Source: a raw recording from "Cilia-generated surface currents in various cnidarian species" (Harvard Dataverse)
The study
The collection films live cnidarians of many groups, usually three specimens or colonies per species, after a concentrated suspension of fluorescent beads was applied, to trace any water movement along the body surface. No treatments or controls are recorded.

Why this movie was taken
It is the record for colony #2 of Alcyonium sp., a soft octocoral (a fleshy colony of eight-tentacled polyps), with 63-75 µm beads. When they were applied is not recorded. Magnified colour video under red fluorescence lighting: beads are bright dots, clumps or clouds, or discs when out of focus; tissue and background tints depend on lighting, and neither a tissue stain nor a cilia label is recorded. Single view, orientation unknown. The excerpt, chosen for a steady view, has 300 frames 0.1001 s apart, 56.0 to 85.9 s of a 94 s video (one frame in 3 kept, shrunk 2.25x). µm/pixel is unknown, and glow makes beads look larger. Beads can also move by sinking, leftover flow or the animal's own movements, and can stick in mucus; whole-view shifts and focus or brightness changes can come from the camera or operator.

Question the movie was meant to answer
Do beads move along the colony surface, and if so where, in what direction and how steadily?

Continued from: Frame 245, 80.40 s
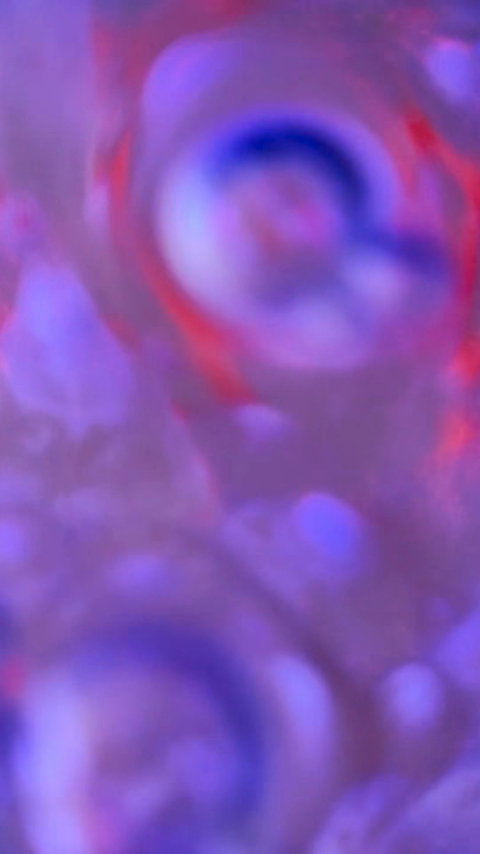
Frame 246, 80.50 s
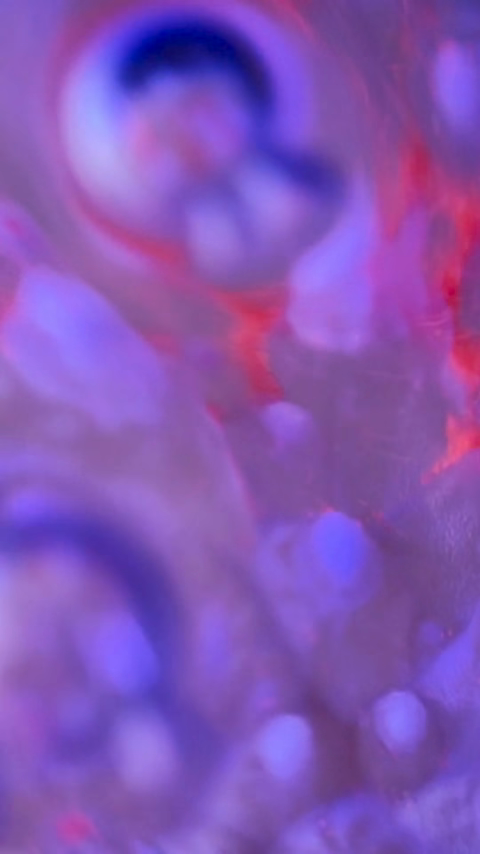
The colony is still being flushed, and now its softer parts probably sway with the water. Two large bubbles travel the same way at similar speed over 0.1 s, while the polyps beneath shift less and not in parallel: the knobs near the cone move one way, and those in the foreground move partly the other. The cone also leans further and looks broader. Uneven displacement fits soft tissue bending or the specimen tilting under the pulse, although motion of the view with parallax, and refraction near the bubbles, could contribute. No knob draws down into its base, so this is not visible contraction.

As one bubble moves off, it uncovers a pale, broad-ended polyp whose surface is nearly free of beads, while beads stay packed in the gap beside it and between the polyps farther along. That strengthens the case for shelter in crevices: exposed epidermis is cleared while recesses keep their load. Thin bead streaks nearby follow the imposed flow and say nothing about cilia.

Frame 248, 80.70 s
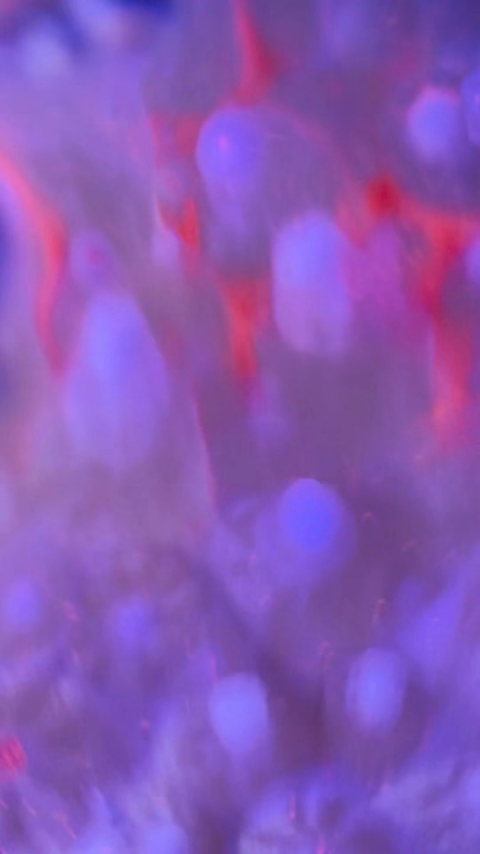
The colony is returning to its earlier outline as the bubbles leave, which shows its polyps riding out the flush passively. At 80.6 s the cone curves around the passing bubble's edge; by 80.7 s, with the bubble nearly gone, it stands upright again, though still blurred and apparently narrow. That quick recovery makes refraction a better explanation than the swaying I inferred at 80.5 s, although the knobs still shift unevenly and some bending remains possible. The foreground knobs smear at 80.6 s and are rounder again by 80.7 s, with no withdrawal.

The departing bubble uncovers the distant polyp, whose rounded knob still carries the small bead cluster at its summit, while thick bead deposits still fill the gaps beside it and its neighbours. The summit cluster is probably gripped by the closed opening or held by mucus, since it has outlasted the flow on an exposed knob; the gaps kept their load because they are sheltered. Several foreground bead streaks share a hooked shape, so they probably record brief shared motion of the view or water, not ciliary transport.

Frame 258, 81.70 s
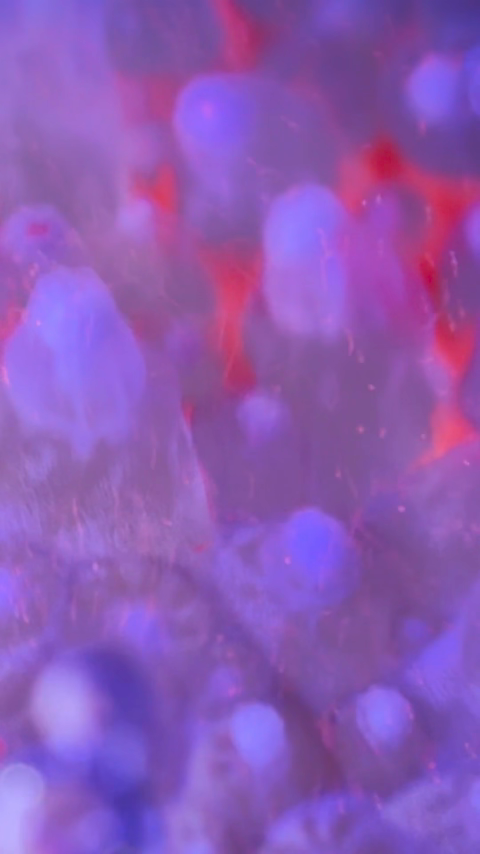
The colony is between pulses of the flush, and its polyps hold their withdrawn form. As the bubble clears by 80.9 s, the conical polyp regains its broad outline and lobed lower margin, so its narrow look was distortion and blur, not contraction.

The view sharpens at 81.2 s and shows the cone's scalloped tip and ledge almost free of beads, so even a folded rim lost most of its load. A smaller mound behind it keeps a compact bead patch at its centre, and the gaps between distant polyps stay packed. Retention therefore varies, probably with how deep or closed the recess is, and mucus may help at that central patch.

Suspended beads now pass the distant polyps as short dashes whose pattern changes between moments, and new bubbles enter over the foreground by 81.7 s. The water is still being driven from outside, so these tracks say nothing about cilia.

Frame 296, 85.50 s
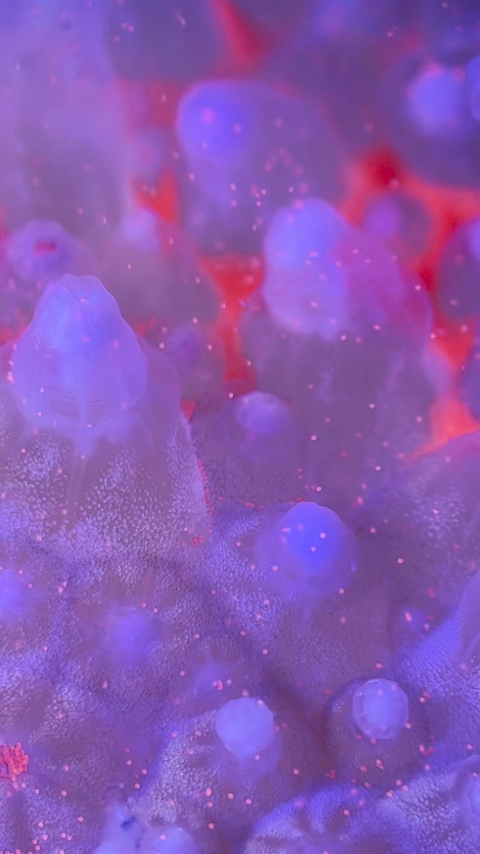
The colony stays withdrawn as the flush dies away, and the water over its cleared surface settles into one general course. Bubbles have mostly left by 83.6 s. By about 84.5 s loose beads over both the foreground mounds and the distant polyps travel mainly in the direction the polyp tips point, at roughly 4 bead widths per second, some faster. They cross knobs, grooves and mounds alike and pass around the knobs, so the stream is water above the tissue, most likely residue of the flush. Its breadth and its start just after the pulses argue against cilia as its driver.

Other beads have probably landed: some near a small central knob hold nearly the same places from 84.2 to 85.5 s. They show no clear transport along the epidermis, though weak ciliary movement would be hard to see in this disturbed water. The streaks at 84.9 s match smearing of the tissue's own texture, so they mostly record view motion.

A dense foreground clump and a small one beside a knob persist. They are better candidates for mucus or deep-fold retention than the beads swept away. Clearing also exposes the granular coenenchyme: its grains approach bead size, too large for ordinary epidermal cells, supporting embedded sclerites.

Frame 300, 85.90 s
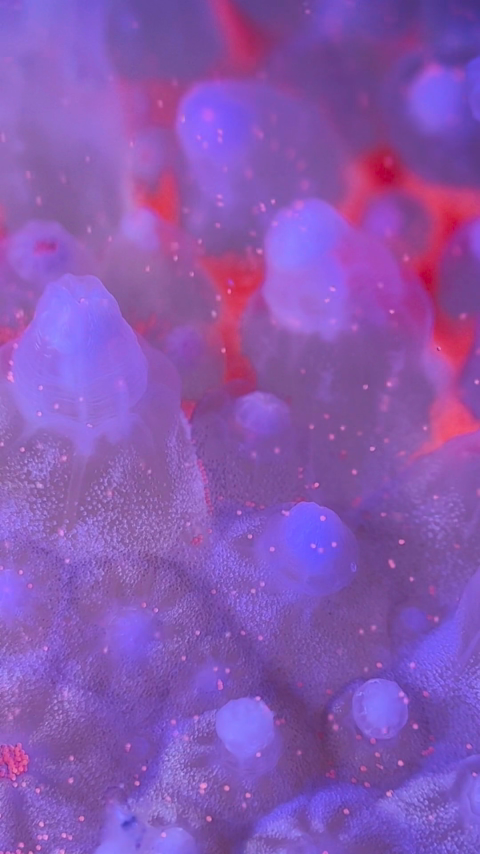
The colony stays withdrawn and still while residual water from the flush carries loose beads over it. With the tissue nearly stationary, beads over the tall polyp travel from its base toward its tip, several bead widths in 0.4 s, and those in the neighbouring gap and over the foreground mounds go the same general way. The stream already seen at 84.5 s therefore persists across the whole field and is not peculiar to this polyp.

The beads are fastest beside and across the tall polyp's knob, slower over its broad lower flank, and some veer sideways across the polyp. Such uneven flow fits water curving around obstacles; steady motion against a fixed background rules out camera movement. Cilia are an unlikely driver, since beads in close contact with the tissue only crept before the flush, at a small fraction of a bead width per second, whereas these cover several each second.

The dense foreground clump and the bead patch at a distant polyp's centre remain, probably held by folds or mucus. The excerpt therefore ends without evidence of organised surface transport, though weak ciliary flow cannot be excluded.

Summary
This soft coral colony stayed withdrawn throughout, its smooth, pale polyp ends projecting from firm, granular coenenchyme, probably stiffened by sclerites. From 56.0 s beads lay in grooves, ledges and radiating folds around apparently closed polyp openings. Whole-view shifts dominated until about 60 s. From then to about 77 s two broad currents passed over the colony, one across the distant polyps and one over the near mounds, while most beads on the tissue stayed put and some crept slowly. The tall polyp's knob moved toward its base by about one bead width between 67.5 and 77 s, from slow shortening, deflation or tilt.

After 77.2 s the water was disturbed, and from 78.6 to about 82 s bubble-laden pulses, almost certainly from the operator, stripped the near mounds first, then the grooves and ledges farther back. Deep gaps and a few clumps kept their beads. No polyp visibly withdrew or opened in the flush; apparent bending was largely refraction or blur. By 85.9 s the colony had nearly its earlier form but was far cleaner, with residual water carrying beads toward the polyp tips across the whole field. Shelter explains most retention; mucus may have helped at persistent clumps.

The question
Beads moved, but mostly through water above the colony. At 60-77 s they streamed from the tall polyp's side across the distant polyp, slowing from about 8 to 4 bead widths per second and then holding near that, and over the near mounds toward the cone, slowing from about 3.5 to 1. The direction was steady to gently turning and the near stream decayed, as leftover handling flow would. The tip-directed flow of about 84.5-85.9 s followed the flush.

On the tissue, creep was slow and local. Three beads on the rounded polyp's flank moved outward from its knob by two to four bead widths over 17 s, about 0.1-0.2 per second (roughly 10 µm/s, if a bead's image is its true size), while a bead beside them stayed fixed. About a fifth of trackable beads over tissue moved more than one bead width in 9.5 s, in directions that differed from place to place. I therefore saw no organised surface stream. Rolling, near-surface water or weak cilia could each cause the creep; beads were large, many were lodged, polyps were closed, and there was no control or measured scale.

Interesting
First, beads mark radiating folds at several polyp summits (58.4, 67.5 s), and a distant polyp kept its central patch after flushing (85.9 s). Mucus or a partly closed opening could grip particles there, a possible route to feeding or cleaning. Confidence: moderate for retention, low for mechanism. Test with mucus staining, close-ups and tracking through re-expansion.

Second, some beads crept outward on a polyp's flank while neighbours stayed fixed (60-77 s), and a tall polyp slowly sank while others held still. Beads may be rolling, or cilia may clear polyps slowly; the sinking may be contraction controlled polyp by polyp. Confidence: high for the creep, low for its cause. Test with smaller beads, killed or cilia-arrested colonies, and a side view.

Third, granular mounds surround smooth, translucent polyp ends (85.9 s). Dense sclerites below and few above could pair firm support with a retractable end. Confidence: fairly high for the boundary, moderate for sclerites. Test with polarised light or micro-CT and stiffness measurements.

